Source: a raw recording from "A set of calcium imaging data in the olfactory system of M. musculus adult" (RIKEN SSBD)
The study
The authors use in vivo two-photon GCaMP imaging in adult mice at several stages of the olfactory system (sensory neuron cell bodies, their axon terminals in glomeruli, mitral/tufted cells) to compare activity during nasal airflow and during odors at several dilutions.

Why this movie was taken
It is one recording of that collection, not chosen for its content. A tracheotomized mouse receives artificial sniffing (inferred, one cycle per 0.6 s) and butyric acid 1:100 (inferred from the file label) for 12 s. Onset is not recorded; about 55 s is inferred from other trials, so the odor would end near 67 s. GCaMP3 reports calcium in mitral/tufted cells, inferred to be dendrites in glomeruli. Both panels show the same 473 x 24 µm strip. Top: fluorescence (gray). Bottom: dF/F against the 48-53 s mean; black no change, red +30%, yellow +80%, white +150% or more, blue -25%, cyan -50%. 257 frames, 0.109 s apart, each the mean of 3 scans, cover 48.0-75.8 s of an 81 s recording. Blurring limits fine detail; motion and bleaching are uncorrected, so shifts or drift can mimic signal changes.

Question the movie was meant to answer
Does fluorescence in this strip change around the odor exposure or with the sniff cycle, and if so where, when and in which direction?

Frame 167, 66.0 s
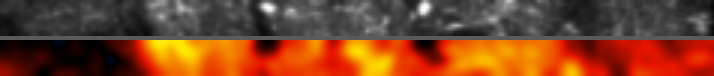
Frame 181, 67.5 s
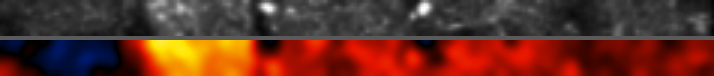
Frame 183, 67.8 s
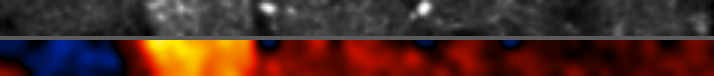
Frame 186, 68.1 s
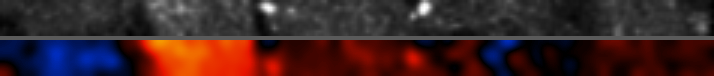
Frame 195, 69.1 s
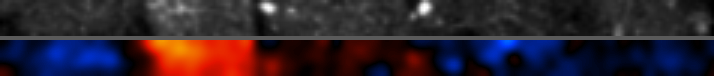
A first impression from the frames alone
One glomerular territory brightens again at odor offset while its neighbours collapse. Frames: this territory averages about +55% late in the odor. It crests near +73% at 67.2 s, higher than on the preceding sniffs, and is still about +65% at 67.8 s. By then the tufts between the spots and beyond the second have fallen to +10-20%. It then loses over a third of its signal near 68 s. Lingering odor explains a slow tail but does not readily explain a crest above the earlier plateau. Inference: the falling concentration may relieve these tufts of lateral inhibition from their neighbours. It may also relieve receptor adaptation or reduced terminal output that had held the response down at high concentration. A change in flow when the valve switches is the dull alternative.

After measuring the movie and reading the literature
One glomerular patch stays active after odor ends
When the odor stops, one patch of mouse olfactory-bulb neuropil keeps about 68-84% of its calcium signal for roughly another second while the neighbouring tufts fall to near baseline, in 4 of 4 trials from one field; the extra brightening at the stop occurred in only 1 of 4.

The tests that would settle the cause (an odor or flow trace, weaker dilutions, clean-air switching, sensory-terminal imaging) could not be run. What follows separates what is seen from that untested cause.

The reader saw one patch of mitral/tufted neuropil brighten again as butyric acid ended while its neighbours collapsed. The brightening is in the pixels but in only 1 of 4 trials. The patch's sniff crests had fallen to 57-62%, then reached about 70% on the last odor sniff and 69% on the next, when neighbouring tufts were below 20%. That is 7.8 points above the best of the previous four crests, where 24 overlapping in-odor windows never exceeded -2.2; it is still below crests four seconds earlier. The three repeats give -11.5, -10.4 and -4.0, and the mean of four trials holds level without rising. Neighbours collapse as sharply in those repeats, so the evidence goes against release from their inhibition as a regular mechanism. A one-off flow or concentration pulse remains possible.

What repeats in 4 of 4 trials is a hold. The patch retains 68-84% of its late-odor signal 0.4-1.6 s after the half-fall of the tufts beyond the second bright spot. Unsmoothed, it first drops below half at 1.1-1.7 s, against 0.1-0.3 s in the compared tufts; two small spots beside the bright somata-like objects keep 39-61%, so the hold is strongest here but not exclusive.

Processing is unlikely to have produced it: three-scan averaging and 4 um blur act equally on neighbours, the gray channel agrees, and the edges are sharp. Low-pass filtering of the neighbours' signal predicts 19-26% where the patch has 32-42%, and loses its sniff ripple.

For about four seconds the tail is sniff-locked in 4 of 4 trials, above every other frequency tested from 1.0 to 3.2 Hz. Lingering odor driving a sensitive, near-saturated glomerulus would do this. Against it, the patch reaches half-rise later than its neighbours in all four trials; in one trial a 0.6 Hz component exceeds the sniff ripple; and other tufts are sniff-locked before odor, so airflow alone can supply a ripple. After 72 s the ripple is no longer distinct. A circuit property of this glomerulus is therefore open.

The nearest paper opened, PMC6175855, shows bulb cells outlasting light stimulation of one glomerulus, though not its neuropil; OFF responses are also known. The source paper could not be reached. One territory in one field, with a plain explanation available, merits low interest.

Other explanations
1) Release from lateral inhibition, or relief of adaptation or terminal depression (the reader's idea): about 8% as the cause of the main crest. For: timing, 1 of 4 trials. Against: no raised crest in 3 of 3 repeats although neighbours collapse as fast, and no rebound in the mean. A weaker release that only supports the hold is not excluded.

2) Persistent activity or slow inactivation within this glomerulus: about 25% for the hold. For: later half-rise, late half-fall, irregular slow transients in the tail (trial 13, about 24% near 73 s). Against: the early tail is sniff-locked in 4 of 4, so input or sniff gating is still present. It may coexist with the best explanation.

3) Slow indicator or buffering only: about 3%. Tested: first-order low-pass filters of 'beyond' or 'between' fitted to A predict 19-26% at +0.4 to +1.6 s where A has 32-42%, with tail ripple 0.1-0.3 where A has 2.9-4.1; a filter slow enough for the tail (tau 3.5-4.8 s) predicts almost no ripple. This assumes A's input has the neighbours' time course.

4) Valve-switch flow or concentration pulse: under 5% for the hold, about 15% for the main crest. 'Beyond' and 'right' are slightly high on the last sniff of that trial (mean residuals +4.3 and +5.3) and 'between' is not. Without a flow trace it stays open.

5) Motion, focus, saturation, averaging or display: under 2% for the hold.

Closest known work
Nearest: PMC6175855 (opened, passages). Laser stimulation of one glomerulus: many interneuron signals and a few mitral signals outlast the light, some interneurons by seconds; mitral TAU_off about 1.7 s; neuropil follows the stimulus closely. Same: outlasting on a similar time scale. Differs: no odor, and its neuropil did not outlast the light.

PMC3578271 (opened, passages): OFF responses in 3% of responding juxtaglomerular cells and 2% of responding glomerular regions. Same: offset-specific glomerular behaviour. Differs: those rise at offset; A's response is a sustained ON response that ends late.

PMC13066794 (opened, abstract and introduction passages): OFF ensembles nearly exclusive of, and anticorrelated with, ON activity, and persistent. A is ON-like after offset.

PMC5951802 (opened, passages): glomerular responses decline slowly until offset; matches the decline during odor.

PMC5890244, PMC9352350, PMC8127944 (opened, passages): no comparable offset measurement in the passages read.

Patterson et al. 2013 (odor afterimage) is recalled only; the search did not return it.

Left as new: only that one identifiable M/T territory does this in 4 of 4 trials under artificial sniffing, with late rise, late fall and a sniff-locked early tail.

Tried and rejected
Offset rebound as a repeatable event: rejected, 0 of 3 repeats, flat mean. A linear forecast from eight sniffs made the main trial look extreme (mean residuals +14.3, +12.4; in-sample sd 1.1), but in-odor forecasts across trials have sd 5.2 and max 9.9, so the main value of 12.5 is only modestly outside, and the repeats give +3.3, -6.1 and +3.9. First-order slow-indicator filter: rejected. Motion, saturation, duplicated frames: rejected for the hold. Simple early-onset high-affinity glomerus: not supported by onset times. My earlier statement that A alone is held was too wide: two small spots also retain 39-61%.

